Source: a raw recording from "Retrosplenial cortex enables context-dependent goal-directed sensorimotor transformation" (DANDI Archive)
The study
Thirsty head-fixed mice learn to lick for water within 1 s of a 3 ms deflection of one whisker, but only while one of two background noises plays; licking after a 10 ms tone is always rewarded. The authors ask how context changes the flow of cortical activity from sensation to movement.

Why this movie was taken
It is one of many sessions, here a calcium-insensitive control (mouse PB191, female, P83). The marker is GFP (mouse line inferred), so brightness changes reflect blood, movement or stray light, not calcium. Widefield view of the left dorsal cortex through the cleared skull; single cells are not resolved. One dF/F panel: anterior right, lateral up, midline along the bottom; the top right corner is outside the brain and can flicker with movement. Grey runs from -2.7% (black) to +4.2% (white), relative to each pixel's 25th percentile in the clip. Each frame averages 15 raw frames at 100 Hz (0.15 s); 200 frames, 0 to 29.85 s, lightly smoothed, no haemodynamic or motion correction. Pixels are 27.8 µm; picture enlarged 2x. Pink noise (whisker rewarded): whisker deflections at 2.9 s (first lick ~3.6 s, water) and 16.0 s (first lick ~16.8 s, water); no-stimulus trial at 27.2 s, no lick response. Other movements are not listed.

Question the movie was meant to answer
Without a calcium signal, does brightness change around whisker stimuli and licking, and if so where and when?

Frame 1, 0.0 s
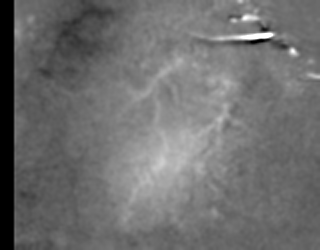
The system is the left dorsal cortex of an awake mouse, where neurons, astrocytes and pial and penetrating vessels share one blood supply. Active neurons normally recruit blood: arterioles dilate, and over about a second or more extra haemoglobin fills the tissue and absorbs both excitation and emitted light. The GFP here does not sense calcium, so a whisker deflection cannot brighten it through neuronal firing. What remains is blood volume and oxygenation, brain movement and stray light. The coming whisker deflections and rewarded licks test how large those contributions are, and whether they resemble the sensory-to-motor sequence seen with calcium indicators.

At 2.9 s before the first whisker stimulus, the cortex is already uneven. Branching vessels stand out brighter than their own low baseline across the central cortex, within a diffuse bright patch that extends toward the midline. Those vessels and the tissue around them probably hold less blood than at other times in the clip, perhaps because arterioles are relatively constricted. A posterior-lateral region is darker, consistent with more blood there. The paired bright and dark edges at the anterolateral border instead suggest that the brain or preparation is slightly displaced, so the mouse may be moving. One frame cannot separate these causes fully.

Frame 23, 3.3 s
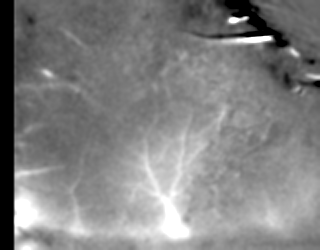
Between 2.7 and 3.3 s, across the whisker deflection, the cortex changes abruptly, but the pattern points to veins and brain movement rather than a barrel-cortex response. Vessels converging on the midline brighten sharply, strongest at their trunk and at the posterior midline. This layout suggests veins draining toward the sagittal sinus, which may briefly hold less blood and so absorb less light. The anterolateral edge darkens at the same time, so the brain or preparation probably shifts too. One guess is that the mouse tenses as it starts to respond, raising intracranial pressure and squeezing these veins; displacement alone could contribute. Functional hyperaemia is usually slower and would add absorbing blood. The change precedes the first detected lick at about 3.6 s, so without a control it could pass for pre-lick medial activity.

Before the stimulus, the lateral vessels and patch brighten until about 1 s, then fade by 2.7 s, consistent with slow spontaneous vasomotion.

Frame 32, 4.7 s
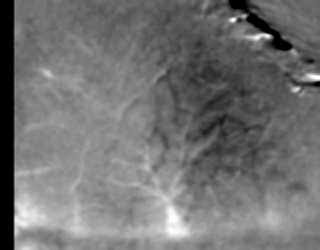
Cortical blood supply now appears to respond regionally, after a broad brightening. From 3.6 to 4.2 s nearly all cortex brightens, most posterior-laterally, where whisker S1 gains about 2%. This peak comes 1.3 s after the deflection and spreads across whisker S2 and auditory cortex, so it does not look like a barrel-cortex response. Wide blood loss may contribute, but the posterior-lateral corner darkens to -2.4% at 3.5-3.6 s and recovers within 0.3 s, too fast for blood, so a lifting shadow probably adds to it.

From about 4.4 s a central-to-anterolateral territory darkens, and it deepens by 4.7 s, as expected if haemoglobin is increasing there. Thin dark branches appear beside vessels that stay bright, so arterioles are probably dilating while neighbouring veins have not yet filled. The onset, roughly 1.5 s after the deflection and 0.8 s after the first lick, fits functional hyperaemia. The territory is centred near tongue and jaw sensorimotor cortex, which suits licking, but whisker stimulus, reward and arousal cannot be separated from it here. Border displacement changes little between 4.5 and 4.7 s while the darkening grows, which argues against motion as the main cause.

The midline-draining vessels stay bright through the first lick, then fade partly. Without a calcium signal, this sequence could mimic early activation followed by regional suppression.

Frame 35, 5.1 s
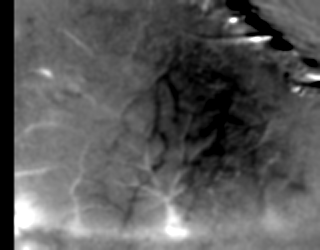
Blood filling of the central-to-anterolateral cortex is accelerating: the territory darkens step by step from 4.7 to 5.1 s, and its core falls below the -2.7% floor, so the peak loss is hidden. The slender branches at its posterior edge darken and sharpen in place, as dilating pial arterioles would, while the tissue between them darkens more diffusely, probably as downstream arterioles and capillaries fill. Their dark path continues medially to a branch near the posterior midline, visible by 4.8 s, which darkens in step with them, so dilation is not confined to the patch. In other work, dilation starting in small vessels spreads upstream to pial arterioles, partly through endothelial signals (PMC7481125, PMC7935492), which could recruit such a branch.

The midline-draining veins remain brighter than their baseline even beside the darkest tissue, so venous filling still appears to lag. The anterolateral edge shifts again, but steady deepening along fixed vessels argues that blood dominates. The posterior midline brightens over the same interval, leaving opposite-signed signals without any calcium sensor.

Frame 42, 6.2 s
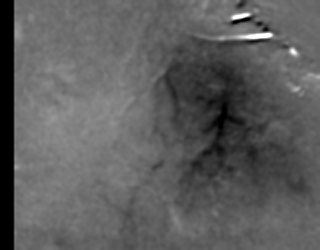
The regional blood-volume increase crests and begins to reverse. The central-to-anterolateral territory is broadest and darkest around 5.4 s, about 2.5 s after the whisker deflection and 1.8 s after the first lick, then lightens steadily to 6.2 s. A rise and fall on this timescale fits functional hyperaemia, with arterioles regaining tone as blood drains. The slender arterioles at its posterior edge and their continuation toward the posterior midline fade too, so narrowing is probably widespread, while a branching vessel in the core stays dark as tissue around it clears. A brighter branch of the midline-draining tree runs beside that vessel and crosses its course, so the dark one is probably a still-dilated arteriole, although a vein carrying outflow is not excluded.

The midline-draining trunk loses most of its brightness between 5.0 and 5.4 s, before the anterolateral border shifts at 5.4-5.7 s, and the posterior midline follows by 5.7 s. Displacement is therefore not the main cause for the trunk. Venous filling that lags the tissue by roughly 0.7 s, or a release of pressure as the mouse relaxes, fits better. The patch outlasts the shift, so blood remains its main cause, although movement may hasten the general recovery.

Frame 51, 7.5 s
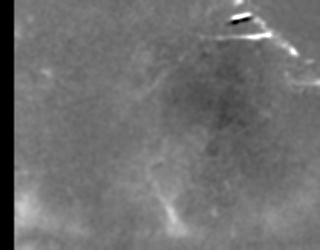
The cortex's blood-volume recovery first stalls, then finishes quickly. Between 6.3 and 6.9 s, posterior-lateral cortex loses its relative brightness and darkens broadly, while the central-to-anterolateral territory and the slender vessel on its posterior edge stay dark or deepen again. My "steady" recovery was therefore only a first phase. This wider filling may reflect a second wave of dilation from continued licking or arousal, though neither is shown.

From 6.9 to 7.2 s the core's branching vessel fades along with its surrounding tissue while the anterolateral border barely moves, so blood is probably leaving both. That shared timing slightly favours an arteriole regaining tone over a vein still carrying outflow.

By 7.5 s only a weak patch remains, but the border has shifted and the midline-draining trunk and posterior midline have brightened, partly recalling the response around the whisker deflection. With no stimulus here, a new movement or pressure change is likely; the trunk's faint earlier brightening suggests displacement is not the whole cause.

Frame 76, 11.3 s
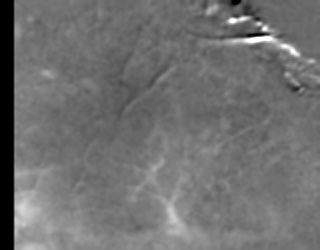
The cortex goes through a second, weaker cycle of blood filling and emptying, with no listed stimulus. The old patch is nearly gone by 8.7 s. By 9.0-9.3 s a shallower darkening, about 0.7%, spans anterolateral to posterior-medial cortex, including the oblique slender vessel, so arterioles probably dilate over a wider territory. It follows the border shift and venous brightening of 7.5-8.1 s by about 1-2 s, much as the first response did. Movement or arousal could therefore drive it without a whisker deflection, though spontaneous vasomotion remains possible.

By 10.1 s the tissue clears, while a slender vessel near the earlier core stands out dark and then fades by 10.7 s. It lies some 60 µm from the branching vessel of 6.2 s, which is no longer dark, and follows a branch of the midline-draining tree. It is therefore more plausibly a separate vein carrying late outflow, and leaves the arteriole reading of the 6.2 s vessel intact.

The midline-draining trunk stays bright throughout, and its branches rebrighten mainly at 11.0-11.1 s, when the border also shifts, so displacement probably adds to any loss of venous blood. By 11.3 s paired bright and dark edges along the oblique vessel and border show that the brain has shifted again.

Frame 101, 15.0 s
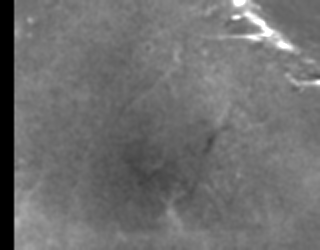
The cortex goes through a third cycle with no listed stimulus, and its stages now separate. By 12.0 s most cortex brightens by up to about 1%, chiefly laterally, and by 12.4 s the midline-draining veins and posterior midline brighten strongly. The veins brighten along their full width, as expected if they hold less absorbing blood, possibly because the mouse strains or tenses. At 13.2 s nearly every vessel instead has paired bright and dark edges, so the whole brain has shifted sideways, probably during a body movement.

Broad brightening returns at 13.8 s, recalling that of 4.2 s, and blood filling follows: by 14.4 s a central-to-medial territory and the oblique vessel darken, while the anterolateral border hardly changes, which favours arteriolar dilation over displacement. By 15.0 s the oblique vessel has recovered and the tissue is clearing, while a short vessel segment anterior to the territory's core darkens. It lies on the path of the dark vessel of 10.1 s, so the same vein probably carries late outflow again.

This order resembles the first trial, so neither whisker deflection nor reward seems necessary for it; movement or arousal is a likelier shared driver. The next whisker stimulus will therefore arrive on an unsettled vascular baseline.

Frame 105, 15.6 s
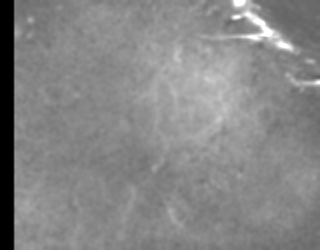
The cortex finishes emptying after the third blood-filling cycle, and its anterolateral part goes past baseline. The central-to-medial dark territory clears mostly between 15.2 and 15.5 s, while central-to-anterolateral cortex becomes brighter than its surroundings by 15.6 s. Thin branches within the medial territory, dark at 15.0 s, disappear as neighbouring slender vessels brighten. Arterioles are therefore probably regaining tone and leaving less haemoglobin in the tissue, although clearing this quickly may also involve a pressure change or the other half of a vasomotor oscillation.

The short vessel segment anterior to the core stays dark while tissue around it clears, then fades by 15.6 s. That lag supports late venous outflow. The anterolateral border hardly moves, so displacement is not the main cause.

All of this precedes the 16.0 s whisker deflection. In a calcium recording, the rising anterolateral patch could pass for anticipatory activity, and it will bias a baseline taken just before the stimulus.

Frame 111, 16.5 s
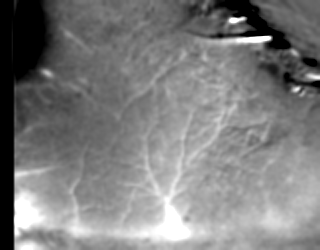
The whisker deflection is followed within about 0.2 s by another venous and mechanical response, well before the first lick near 16.8 s. From 15.6 to 15.9 s the cortex is still overshooting: the anterolateral patch and slender vessels, probably arterioles, keep brightening as blood leaves them, while the border holds still. At 16.1 s the midline-draining trunk brightens and the border begins to shift. By 16.2 s the veins' converging branches stand out, and the trunk and posterior midline intensify to 16.5 s. Paired edges on anterior vessels and the border confirm displacement, but the broadly bright trunk again suggests less venous blood, perhaps squeezed out as the mouse tenses.

The posterior-lateral corner falls below the display floor within 0.3 s, too abruptly for hyperaemia; movement-related shading or stray light is likelier. Barrel cortex shows no focal response: it dims from about +1.3% at 16.1 s to +0.3% at 16.5 s together with the rest of lateral cortex, so the same shading probably reaches it. The pattern repeats the first trial, so stimulus-triggered movement could masquerade as pre-lick medial activation, and here also as early whisker-cortex suppression.

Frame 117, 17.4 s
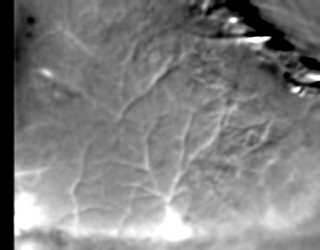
The cortex passes through the first lick near 16.8 s in its venous and mechanical phase, without clear regional blood filling yet. The midline-draining trunk and posterior midline stay bright throughout, so venous blood probably remains low there, perhaps because the mouse stays tense while it licks; sustained displacement could contribute.

The oblique lateral vessel loses its brightness by 16.8-17.2 s, as its arteriole may start to refill. At 17.4 s, however, it and many other vessels abruptly gain paired bright and dark edges, so the brain has shifted again and its calibre can no longer be judged. The earlier anterolateral overshoot also fades, but no broad dark territory replaces it, fitting the roughly 1.5 s delay of the first trial.

The posterior-lateral darkness lifts at 16.8 s, returns at 17.0-17.2 s and lifts again by 17.4 s. Blood cannot plausibly leave and refill tissue that fast, which strengthens the case for shadowing or stray light, possibly from a moving ear or other body part.

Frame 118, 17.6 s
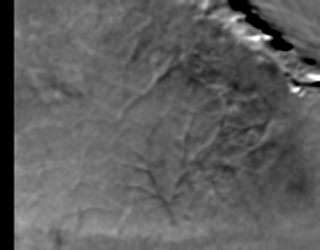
The medial veins abruptly lose their low-blood state about 0.8 s after the first lick. Within 0.15 s, the midline-draining trunk and its nearest converging branches switch from bright to dark, and the bright posterior midline fades to near its surroundings. Veins are compliant, so one explanation is that the mouse relaxes, pressure falls and blood refills them. The anterolateral border also shifts, however, so displacement or a change in focus must contribute. The oblique lateral vessel keeps its paired edges while the trunk reverses, so a uniform sideways shift cannot explain everything.

This resembles the loss of venous brightness at 5.0-5.7 s in the first trial, but is faster and comes sooner after the lick, before any broad blood-filled territory has formed. Anterior cortex darkens in the same step, most visibly anteromedially. The timing would suit the start of hyperaemia, but a change this sudden is more likely mechanical; arteriolar filling should deepen it over the following frames.

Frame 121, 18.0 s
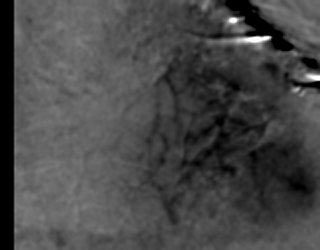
The anterior cortex now fills with blood, as predicted, while the medial veins pass through a brief rebound. By 17.7 s the midline-draining trunk darkens along its full width, then fades partly by 18.0 s. If the mouse has relaxed, the compliant veins could refill quickly and then pass the excess toward the sinus. Blurred fine vessels at 17.7 s and a border shift by 17.9 s mean that movement or focus contributes.

Between 17.9 and 18.0 s the border barely changes, yet tissue from central to anterior cortex deepens and slender branches anterior and lateral to the trunk sharpen as dark lines. Arterioles are therefore probably dilating there, about 2 s after the whisker deflection and 1.2 s after the first lick, close to the first trial's delay. The anteromedial focus darkened mostly in one step by 17.7 s, so shading or displacement may add to its blood signal. Without a calcium sensor, this could again pass for suppression of frontal cortex after licking.

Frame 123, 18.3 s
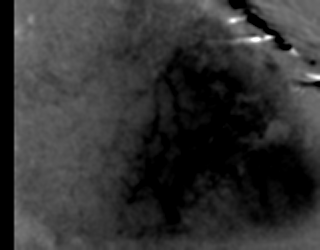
Blood now appears to fill tissue and veins together, rather than tissue first as in the first trial. By 18.1 s the midline-draining trunk and its converging branches darken and broaden along their full width; by 18.3 s the tissue between them follows, merging with the anteromedial focus into one central-to-anterior territory. Much of it is below the -2.7% floor, so its peak is hidden.

The timing, 2.1-2.3 s after the whisker deflection, matches the first trial's hyperaemia, but part of the change is global. Within 0.15 s almost the whole visible cortex, posterior-lateral areas included, drops by about 0.5-1%, too evenly and too fast for regional dilation alone. Outflow may be impeded as the mouse strains, or compliant veins may refill as it relaxes; a change in lighting is also possible. The border shifts slightly, yet the vessels darken without paired edges, so displacement is not the main cause. Regional hyperaemia is still the likely reason why the central-to-anterior territory lies so far below posterior cortex.

Because several slender branches I called arterioles at 18.0 s join the trunk and darken with it, some are probably venous tributaries.

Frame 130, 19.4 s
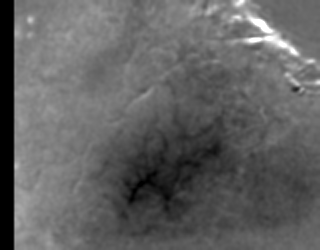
Blood is leaving the anterior cortex while the medial veins swing through one more emptying and refilling. By 18.5 s, within 0.15 s, the diffuse darkness lifts by about 0.5-1% across the whole cortex, leaving slender vessels, the core's branching vessel and the branch near the posterior midline sharply dark. Tissue cannot plausibly lose hyperaemic blood that fast or evenly, so pressure, displacement or shading was adding to the 18.3 s peak.

The trunk loses its darkness at 18.5-18.6 s as the posterior midline brightens, then trunk and converging branches darken again to 19.2 s and fade by 19.4 s. The border's swings partly match, but the trunk is dark again at 19.2 s with the border bright, so displacement alone does not explain it; venous pressure changes with body movement probably contribute.

Meanwhile anterior tissue clears more gradually until 19.2 s, consistent with arterioles regaining tone, before the whole cortex brightens by about 0.8% in one more step. The lower stem of the core vessel and, most clearly, the posterior-medial branch stay dark. They seem to converge on the trunk, which would suit veins carrying outflow, but the posterior-medial branch darkened with the arterioles at 4.8-5.8 s while this trunk was bright, which favours a dilated arteriole.

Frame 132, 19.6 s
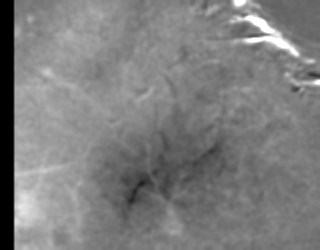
The medial veins swing back to their low-blood state, and the anterior cortex loses most of its remaining darkness along with them. Most of the diffuse clearing comes by 19.5 s, as the posterior midline brightens, and the whole cortex shares a step of about 0.7-0.9%; by 19.6 s the midline-draining trunk and its converging branches turn from dark to bright. Arteriolar narrowing alone is unlikely to act so fast and so widely. A pressure rise, perhaps as the mouse tenses, could squeeze blood from the compliant veins, on top of slower recovery of arteriolar tone. The border's edges thicken by 19.5 s, so displacement or shading probably contributes, although the trunk brightens as a broad band rather than paired edges.

The posterior-medial branch stays dark while its apparent link to the trunk disappears and a bright venous branch crosses its anterior end. It is therefore probably a separate, still-dilated arteriole, as its darkening in the first trial suggested. The stem of the core vessel also stays faintly dark beside a brighter vein branch, so it may be in the same state.

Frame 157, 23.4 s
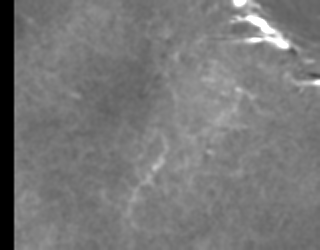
The cortex empties its hyperaemic blood and overshoots. At 20.3 s diffuse darkness first returns around the posterior-medial branch rather than the earlier core, and a second patch appears anteromedially as the midline-draining trunk loses its brightness. The clearing at 19.6 s was therefore partly a transient pressure or movement effect over dilation that persisted.

The tissue then clears from the anterolateral side: a bright patch appears there by 20.9 s, and the medial territory is nearly clear by 21.6 s. Dark converging venous branches appear at 21.2-21.3 s, before the border shifts, and may carry late outflow.

The posterior-medial branch, dark until 20.3 s, brightens along the same path from about 21 s and is bright and continuous by 23.4 s. A dilated arteriole narrowing past its baseline explains this better than venous outflow. A second vessel, on the path of the vein branch that was dark at 10.1 and 15.0 s, is already bright by 20.3 s, peaks near 22.8 s and fades by 23.4 s. It probably holds less blood for a time, so arteriole and vein rebound on separate schedules.

Lateral tissue darkens mildly by 23.4 s, perhaps through vasomotion. In calcium data, this overshoot could mimic late activation seconds after licking.

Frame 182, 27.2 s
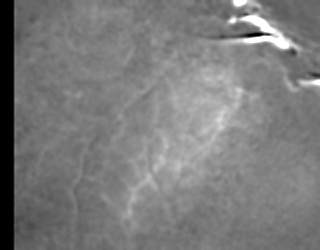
The cortex settles into a low-blood state that waxes and wanes. Anterolateral tissue brightens to about +1.8% at 24.0-25.4 s, sinks to +0.9% by 26.4 s as most of the cortex dims, and recovers by 27.2 s; such a swing over a few seconds fits vasomotion. The posterior-medial branch stays bright throughout, suggesting a narrowed arteriole. At the patch's medial edge the vein branch is bright again by 24-25 s, and by 27.2 s the core vessel brightens beside it, as if its arteriole has narrowed too. The patch survives border shifts in both directions, so displacement is not its main cause. Lower arousal between trials might favour this constricted state.

The medial veins meanwhile refill slowly. The posterior midline drifts from +0.8% at 24.2 s to -0.4% by 26.9 s, and the midline-draining trunk shows as a faint dark line by 26.4 s, before any trial begins.

Because the reference is each pixel's 25th percentile, repeated blood filling pulls it down; what I called overshoot at 15.6 and 23.4 s may be partly a return to resting blood volume.

By 27.2 s, fine paired edges appear along posterior, oblique and core vessels, so the brain has shifted. No whisker deflection occurred, and the trunk brightens only slightly and briefly, so this shift lacks the venous response seen in rewarded trials.

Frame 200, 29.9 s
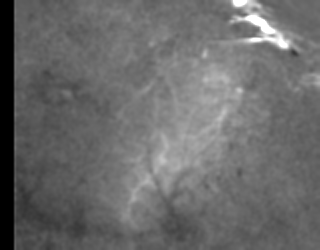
After the no-stimulus trial the medial veins keep taking up blood, continuing a refilling that began before it and opposite to their brightening around both whisker deflections. By 27.6 s the midline-draining trunk and its converging branches stand out dark, and the posterior midline darkens with them; both reach about -1% near 28.7 s. The trunk stays darker than its surroundings to 29.9 s, even at 29.4 s when the border regains its 27.2 s appearance, so displacement alone cannot explain it. Compliant veins probably refill as pressure falls in a relaxed mouse.

A shallow darkening, about 0.8%, crosses the whole cortex by 28.5 s and reverses by 29.3 s, dimming the anterolateral patch with it. It matches the unprompted dips at 9.0 and 26.4 s, so weak vasomotion is likelier than a response to the trial. The posterior-medial branch stays bright to the end, as expected of a constricted arteriole, and no deep, regional hyperaemic territory forms within 2.7 s.

Without a calcium signal, then, brightness does change around whisker stimuli and licking: medial veins and movement first, regional blood filling 1.5-2.5 s after the deflection. Similar unprompted cycles implicate movement or arousal, and one quiet trial is thin evidence.

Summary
Without a calcium sensor, this cortex still produces strong signals, because blood absorbs light, vessels change calibre and the brain moves. Around the first whisker deflection (2.7-3.3 s) the medial veins brighten, probably by losing blood as the mouse tenses. Nearly all cortex then brightens, most posterior-laterally (3.6-4.2 s). Central-to-anterolateral tissue, near tongue and jaw sensorimotor cortex, darkens from about 4.4 s and peaks near 5.4 s, as expected if arterioles dilate. It mostly clears by 7.5-8.7 s.

Weaker cycles follow with no listed stimulus (about 7.5-10.7 and 12.0-15.6 s). The second deflection repeats the venous response (16.1-16.5 s). The veins abruptly reverse at 17.6 s, and central-to-anterior tissue is darkest near 18.3 s, where an almost uniform drop across cortex shows that pressure or lighting adds to hyperaemia. Tissue clears by about 21.6 s, then stays in a fluctuating low-blood state with bright, probably narrowed arterioles (22-30 s), which may partly be resting volume. Medial veins darken slowly from about 25 s, before and after the no-stimulus trial, which is followed only by a shallow cortex-wide dip (28.5 s).

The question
Yes, brightness changes around whisker stimuli and licking. Medial veins and posterior midline brighten before the first lick (3.3 and 16.5 s), alongside displacement and a brief posterior-lateral shadow. Regional darkening follows: central-to-anterolateral at 4.4-5.4 s, and central-to-anterior at 17.9-18.3 s. No focal barrel-cortex response is evident; whisker cortex follows its surroundings, dimming before the second lick and brightening by about 2% after the first. In calcium data these signals could pass for early medial activation followed by frontal suppression. Other GFP recordings also show sensor-sized changes without a sensor (PMC12119086).

The movie answers where and when clearly for this clip, but why only partly. Unprompted cycles (9.0 and 14.4 s) point to movement, arousal or vasomotion, but there are only two hits and one no-stimulus trial, body movement is not listed, and the strongest signals clip. Another session of this mouse helps: the same early venous brightening and corner shadow appear with a whisker hit, a tone hit and an unrewarded lick without any stimulus, so neither whisker deflection nor water is needed. The deep tissue darkening there followed only the two rewarded trials.

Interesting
1. Medial veins brighten within about 0.2-0.4 s of each deflection, too fast for ordinary hyperaemia. Startle or preparatory tensing may raise pressure and squeeze them. In other mice, draining veins beside the sagittal sinus lose haemoglobin early at locomotion onset, before arterioles fill (PMC11931294). Confidence is moderate for a vascular part, low for pressure. Test with intracranial pressure, muscle recordings and motion-registered vessel diameters.

2. A branch near the posterior midline changes independently of the vein trunk beside it: it is dark while the trunk is bright (4.8-5.8 and 19.6 s) and bright while the trunk is dark (27.6-29.9 s), and it darkens in step with the slender arterioles it continues into. It is probably an arteriole beside a vein. Confidence is moderate to high. Test with an intravenous dye bolus, which reaches arteries first, and two-photon diameter measurements.

3. Cycles without a listed stimulus repeat the order of veins first, then tissue 1-2 s later (7.5-9.0 and 12.4-14.4 s). Spontaneous movement or arousal may drive the same vascular programme as the task. Confidence is low to moderate, as dips of similar size without venous brightening (26.4 and 28.5 s) suggest vasomotion too. Test by aligning many sessions to facial movement and pupil size, and by blocking noradrenergic signalling.

